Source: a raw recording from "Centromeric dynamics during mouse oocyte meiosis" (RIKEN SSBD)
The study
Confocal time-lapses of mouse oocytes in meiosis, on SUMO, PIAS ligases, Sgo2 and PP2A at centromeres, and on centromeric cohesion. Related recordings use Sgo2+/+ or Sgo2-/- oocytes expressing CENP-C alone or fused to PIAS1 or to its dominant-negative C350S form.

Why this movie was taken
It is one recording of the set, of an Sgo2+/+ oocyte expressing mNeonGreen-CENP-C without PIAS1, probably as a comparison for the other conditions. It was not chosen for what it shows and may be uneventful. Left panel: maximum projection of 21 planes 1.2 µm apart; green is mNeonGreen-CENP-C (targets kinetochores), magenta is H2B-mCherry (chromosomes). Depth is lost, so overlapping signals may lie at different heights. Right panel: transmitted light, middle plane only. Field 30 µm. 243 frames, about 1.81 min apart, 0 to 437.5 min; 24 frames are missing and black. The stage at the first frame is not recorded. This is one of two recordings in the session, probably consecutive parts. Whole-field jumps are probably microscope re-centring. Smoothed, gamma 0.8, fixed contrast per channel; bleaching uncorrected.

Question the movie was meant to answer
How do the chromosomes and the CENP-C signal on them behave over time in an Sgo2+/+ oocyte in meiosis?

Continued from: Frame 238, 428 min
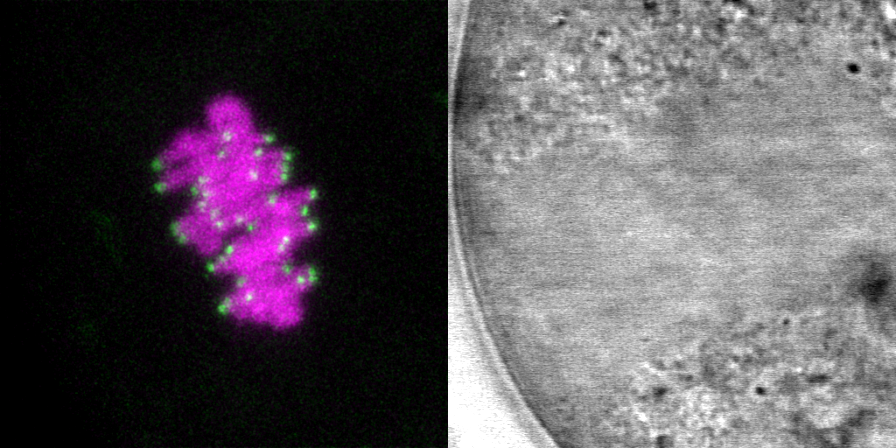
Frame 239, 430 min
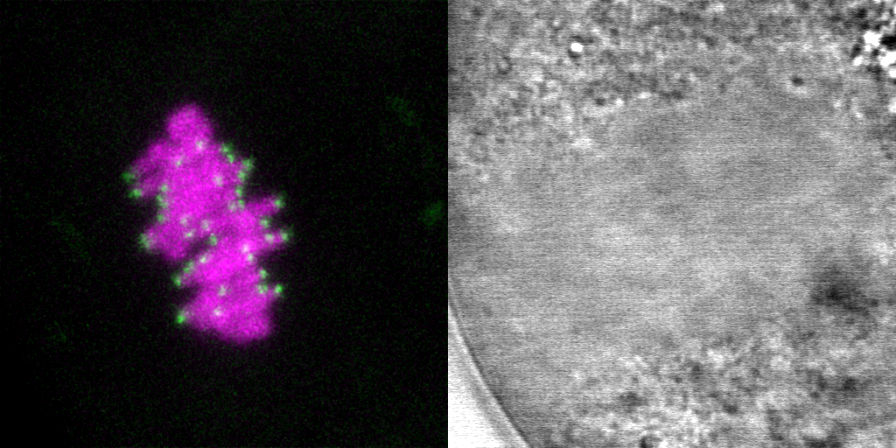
The spindle makes only a small adjustment over these two minutes, and metaphase I, or late prometaphase, continues. Chromosomes, oocyte surface and a dark cytoplasmic body all shift together by 2-3 µm, so this is re-centring or drift. The chromosomes come no measurably closer to the surface, so this step adds nothing to the case for migration.

The bivalent group turns by about 4°, and the bivalents fan out slightly along both pole-facing edges. On the edge facing away from the surface, two bodies now look more tapered, with CENP-C at their tips, and the notch beside one deepens to about 2 µm. Small kinetochore movements could explain this, but so could the turn, which also exposes a row of foci on the opposite edge.

Faint polar material is now in view on both sides, still about 25 µm apart, giving no sign of anaphase elongation. The homologues have not separated into two masses.

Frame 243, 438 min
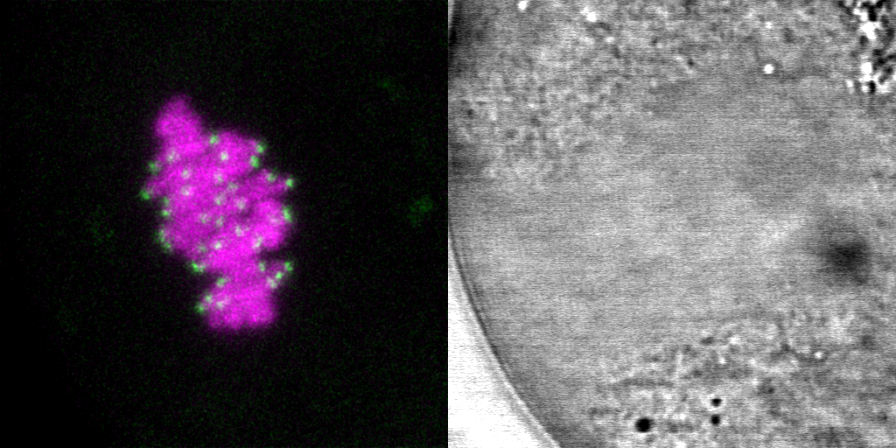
The spindle evens out its pull on the bivalents, and the recording ends in metaphase I, or late prometaphase, without visible anaphase. The two tapered bivalents and the notch beside them on the edge facing away from the surface are largely smoothed over by 432 min, so that displacement was brief. More CENP-C foci then appear across the chromatin as well as along both edges. The faint polar patches end nearer together, about 21 against 24 µm, without the pole line turning in the image. The spindle axis tilting out of the projection plane would explain both, although a real shortening is possible.

A block of bivalents at one margin is set off by clefts on both pole-facing sides but keeps CENP-C on each, so it looks intact. The chromosomes come no measurably closer to the oocyte surface.

Over the whole recording, CENP-C stays punctate at kinetochores on linked, repeatedly displaced bivalents. Because the homologues never separate here, the movie cannot show whether Sgo2 protects pericentromeric cohesion at anaphase I.

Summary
The meiosis I spindle pulls homologous kinetochores, marked by mNeonGreen-CENP-C, toward opposite poles, while crossovers and arm cohesion presumably hold each bivalent together. At 0 min the bivalents are separate and spread over about 15 µm. By 9 min inner ones lie more parallel, and by 43 min the group has shortened along the pole axis from about 13 to 11 µm, through congression, a less oblique view or both. After that, individual bivalents repeatedly stretch poleward and return, for example at 81-92, 123-134, 141-155, 193-221 and 309-331 min. Such reversals suggest fluctuating microtubule pull on intact linkages. The widening at 143 min looked like possible anaphase but reversed by 155 min. The pole line and bivalent columns turn by about 100° up to 300 min and then partly back. The projected distance between the poles varies from about 21 to 29 µm, and the group looks deepest, about 15 µm at 228-239 min, when the poles look closest, so much of its change in depth is probably tilting of the spindle. After about 400 min the band stays 9-10 µm deep, and the oocyte surface comes about 3 µm closer to the chromosomes, gradually, by 436 min, perhaps through spindle migration. At 438 min the oocyte remains in metaphase I or late prometaphase, without visible anaphase.

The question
The movie answers this partly. CENP-C stays punctate on the chromosomes throughout. About 35-40 foci can be counted from start to finish, close to the 40 expected of 20 bivalents with paired sister kinetochores, and many bivalents carry foci toward both pole-facing ends (0, 74 and 284 min), consistent with bi-orientation. Foci in margin bivalents usually lie about 2-3.5 µm apart, varying with both pull and tilt. Bivalents form a loose band that repeatedly loses and regains order, and its tightening after 400 min is not well explained by tilt, since the poles then look closer and not farther apart. The homologues never form two masses, so neither their segregation nor protection of pericentromeric cohesion by Sgo2 can be judged. In another Sgo2+/+ oocyte from the same session, expressing the same fusion, homologues separated between two frames at about 223 min and a polar body followed, so anaphase could be seen with this method and simply did not come here. Projection and uncorrected bleaching prevent conclusions about tension or CENP-C amount, and two oocytes whose starting stages are not recorded do not show which timing is usual.

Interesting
1. Faint CENP-C-channel patches persist beyond both ends of the chromosome group, and one forms a multipart arc or ring at 293-295 min. The dividing sister recording shows similar patches around its spindle. They may be acentriolar microtubule-organizing centres, which form the poles of mouse oocyte spindles (PMC4501430), that bind the fusion or autofluoresce. Pole location is fairly certain, identity is not. Pericentrin staining and uninjected or mNeonGreen-only oocytes would test this.

2. Bivalents make repeated, reversible poleward excursions for more than five hours, and anaphase does not follow. Unstable attachments may keep the checkpoint active; in other mouse oocytes even one bivalent can do so (PMC3220673). The reporters or imaging may also slow progress, although the sister oocyte divided under the same conditions, and this one may have started at an earlier stage. The excursions are likely real, the cause unknown. Tracking kinetochores in 3D, imaging Mad2, inhibiting Mps1 and comparing unimaged oocytes would help.

3. The spindle region turns and tilts with its chromosomes and later nears the surface. Actin-driven movement is possible, but rolling of the whole oocyte is not excluded, so confidence is low to moderate. Imaging the whole oocyte with fixed surface landmarks, with and without actin or formin-2 inhibition, would separate these.

